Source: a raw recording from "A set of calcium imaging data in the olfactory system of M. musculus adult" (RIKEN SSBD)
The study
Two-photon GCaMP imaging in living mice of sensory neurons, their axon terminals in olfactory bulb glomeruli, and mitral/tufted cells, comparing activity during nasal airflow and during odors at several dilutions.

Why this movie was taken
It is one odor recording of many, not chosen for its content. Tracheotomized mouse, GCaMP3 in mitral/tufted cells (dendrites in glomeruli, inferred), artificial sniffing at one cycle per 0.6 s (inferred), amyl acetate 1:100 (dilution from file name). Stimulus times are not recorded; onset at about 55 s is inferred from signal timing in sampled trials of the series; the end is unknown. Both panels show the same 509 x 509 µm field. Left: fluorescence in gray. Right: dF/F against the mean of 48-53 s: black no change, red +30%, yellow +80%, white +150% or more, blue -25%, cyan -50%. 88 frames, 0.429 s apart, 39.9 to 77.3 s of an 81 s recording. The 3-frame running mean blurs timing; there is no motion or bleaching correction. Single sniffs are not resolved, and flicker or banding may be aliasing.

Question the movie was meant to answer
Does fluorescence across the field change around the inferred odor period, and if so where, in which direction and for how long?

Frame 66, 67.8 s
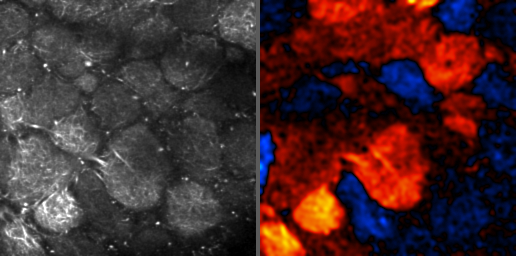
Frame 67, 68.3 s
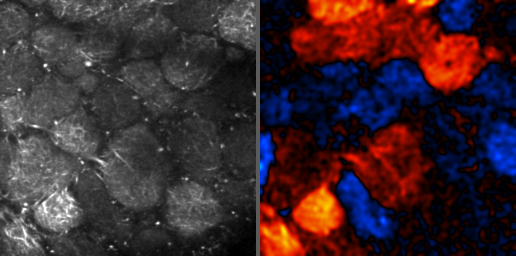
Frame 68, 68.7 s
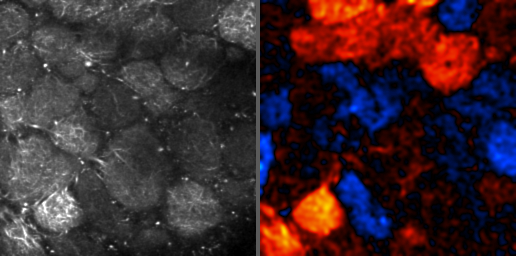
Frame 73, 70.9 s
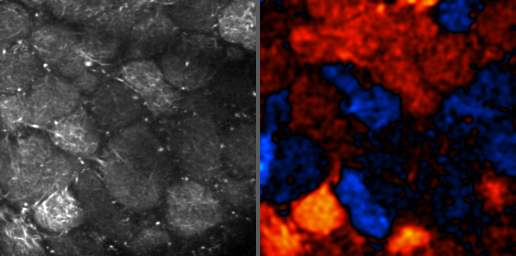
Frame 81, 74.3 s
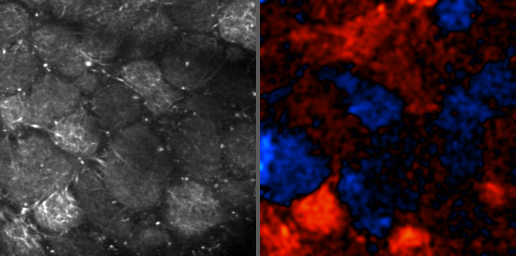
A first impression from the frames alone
After-odor undershoot does not scale with the preceding excitation: one of the strongest responders has almost none. Seen: the oval glomerulus reaches about 90% and stays near 50-65%, yet settles close to reference after 68.7 s. The wedged glomerulus, excited only about 10-20%, falls to about -14%; the between glomerulus reaches about -10 to -18%. Inference: a cell-intrinsic after-effect (calcium-activated potassium current, acidification dimming the sensor, bleaching) should be largest where calcium rose most. The mismatch favours a circuit or sensory-axon cause, for example glomeruli that normally carry airflow drive losing it. The oval followed the baseline sniff rhythm only weakly, so it may have little airflow activity to lose.

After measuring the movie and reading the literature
After-odor dimming is unrelated to odor response strength
In one patch of mouse olfactory bulb, how far relay units dim below their starting level after an odor could not be predicted from how strongly the odor excited them, and six of the seven dimming units with a measurable sniff rhythm temporarily lost much of that rhythm.

What cannot be settled comes first. The decisive tests, stopping airflow at odor offset or imaging sensory axons, are not in this dataset excerpt. The reader's own predictor, baseline sniff rhythm, came out against it: it does not predict undershoot depth (rho 0.05 in 26 ROIs). Everything below is one field of one animal in three trials.

The observation stands. The oval glomerulus reaches about 100% dF/F, stays at 60-73%, then sits at its starting level (69-74 s mean +0.9, -0.7, 0.0%). The wedged glomerulus beside it, excited by 16-19%, falls 10-15%; the between, far-edge and large lower-left glomeruli also fall. Depth is unrelated to odor response (rho -0.10, n=26; -0.06, n=12, with a wide interval). Of seven strong responders four undershoot, two stay excited and only the oval returns to reference. Amplitude scaling therefore fails mainly through the oval and through weak responders that fall deeply. Frame averaging and drift (below 0.3 pixel) cannot make a seven-second level that differs between neighbours.

The reader's inference is partly supported. A calcium-scaled after-effect acting alone is unlikely. One whose strength differs between glomeruli is not excluded. Airflow does not simply stop: the movie holds a 0.66 Hz line, the alias expected of 0.6 s sniffs, and in none of 11 rhythmic glomeruli without undershoot does it fall below 0.7 of baseline. In rhythmic glomeruli that undershoot it does so in six of seven soon after the odor and in five of seven later, by the strictest criterion four of seven. The wedge regains its rhythm as it recovers. The far-edge glomerulus is the exception, and two of the six had already lost rhythm during the odor.

So some glomeruli seem to lose ongoing sniff-driven activity, and the oval, almost without rhythm, may have little to lose. That is inference. Counter-cases are real: two strongly rhythmic glomeruli (27, 17) do not undershoot, and one with little rhythm (241) falls 10%. Plain sensor dimming could mimic rhythm loss if 74-88% of baseline light were static, which the unsubtracted offset leaves open though unlikely. Residual excitation could hide an undershoot in the oval. Sensory-neuron adaptation and bulb inhibition cannot be told apart.

The nearest opened paper, PMC13066794, reports after-odor suppression and OFF excitation across mouse glomeruli. What may be new is the lack of relation to amplitude, glomerulus by glomerulus, and the accompanying rhythm loss. PMC8059884 links mitral/tufted suppression to reduced glutamate, which fits loss of drive. The source paper could not be read, so whether it plots this is unknown. I rate this a careful new case of a known phenomenon.

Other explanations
1. Cell-intrinsic after-effect that scales with calcium rise, as sole cause (calcium-activated potassium current, acidification, bleaching). For: 4 of 7 strong responders undershoot. Against: the oval; the wedge and far-edge fall 12-14% after 16-19% excitation and recover in 4-8 s, unlike bleaching; 13 and 15 are below reference through most of the odor; no amplitude relation. About 10% as sole cause. A version whose strength differs between glomeruli is not excluded.
2. Multiplicative sensor dimming explaining both undershoot and rhythm loss. It would need 74-88% of baseline light to be static in the six losing glomeruli. The detector offset was not subtracted, so a static fraction exists, of unknown size. Not ruled out; unlikely for all six, and the same dimming would not be expected to spare the oval. About 8%.
3. Oval undershoot masked by residual excitation. For: slightly later fall (half-fall 68.2 s vs 67.4-67.8 s); 11 and 12 stay excited to 77 s. Against: flat near zero for about 7 s in 3 of 3 trials, with odor-period rhythm gone (4.85 to 0.14%). About 15-20% for the oval; if true, the main exception to amplitude scaling weakens.
4. Lateral inhibition from glomeruli excited after odor (3, 5, 6, 11, 12, 19, 21, 22, 25). For: the wedge borders 11. Against: distance does not significantly predict depth (rho 0.36, p 0.15), a weak test. It remains one route within the best explanation.
5. Global airflow loss at odor offset: contradicted, as 0 of 11 rhythmic non-undershooters lose rhythm. Below 3%.
6. Offset or dark floor in the oval: its baseline gray level (0.18) equals those of 9 (0.18) and 23 (0.16); absolute change -0.31 vs -3.51 and -2.56 (gray x100). Below 5%.
7. Drift or focus: drift too small, and opposite signs in neighbours. Below 3%.

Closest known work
Nearest: PMC13066794 (opened by keyword passages), two-photon GCaMP6f of mouse mitral/tufted glomeruli. Odor-excited glomeruli are suppressed after offset, and suppressed ones become active; ON and OFF vectors are anticorrelated; mechanism left open. Same: after-odor suppression and OFF excitation. Differs: here ON-post correlation is -0.03, or -0.38 without the persistent 11 and 12. Left as new, in passages read: the glomerulus-by-glomerulus lack of relation to amplitude, and sniff-rhythm loss accompanying undershoot.
PMC8059884 (opened by keyword passages): suppressive mitral/tufted calcium responses nearly always come with reduced glutamate. Supports loss of drive; mainly the odor period and just after.
PMC4585128 (opened by keyword passages): habituation after 30 s odor attributed to sensory-neuron adaptation. Probes the next odor response, not the baseline after offset.
PMC6397952 (opened by keyword passages): mitral/tufted responses to concentration decrements scale with step size, not duration. Awake spiking, one-sniff scale.
PMC5719977 (opened by keyword passages): adaptation to background odors; no matching passage.
PMC6397951, PMC7335155: abstracts only.

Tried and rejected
Baseline rhythm as predictor of depth: no relation. Among 11 undershooters in absolute units rho is -0.85, but post hoc and mostly shared brightness; in dF/F -0.52, p 0.10, with the oval added -0.63, p 0.03, and among excited ones only -0.31. Odor mean, peak, late level, integral: no relation. Distance from OFF-excited glomeruli: not significant. Reference drift: 40-47.5 s means have SD 1.6% across ROIs (oval 0.1-0.5%).
Could processing produce it? The 3-frame mean blurs timing by about one frame and attenuates 0.66 Hz about five-fold (calculated), so weak rhythms can be missed; it cannot make a level last 7 s or a rhythm drop only in some glomeruli. Rhythm is an alias, so its size is not the true sniff modulation, and a change in sniff waveform could alter it. Percentages depend on the unsubtracted offset (gray-panel values are about 1.45 times larger). The excerpt stops at 77.3 s, so full recovery is unseen. Short-window rhythm is noisy: baseline ratios reach 1.2 in log2 for weak ROIs. In the earlier draft I wrote that dimming cannot explain rhythm loss; a check shows that it could with a large static background.

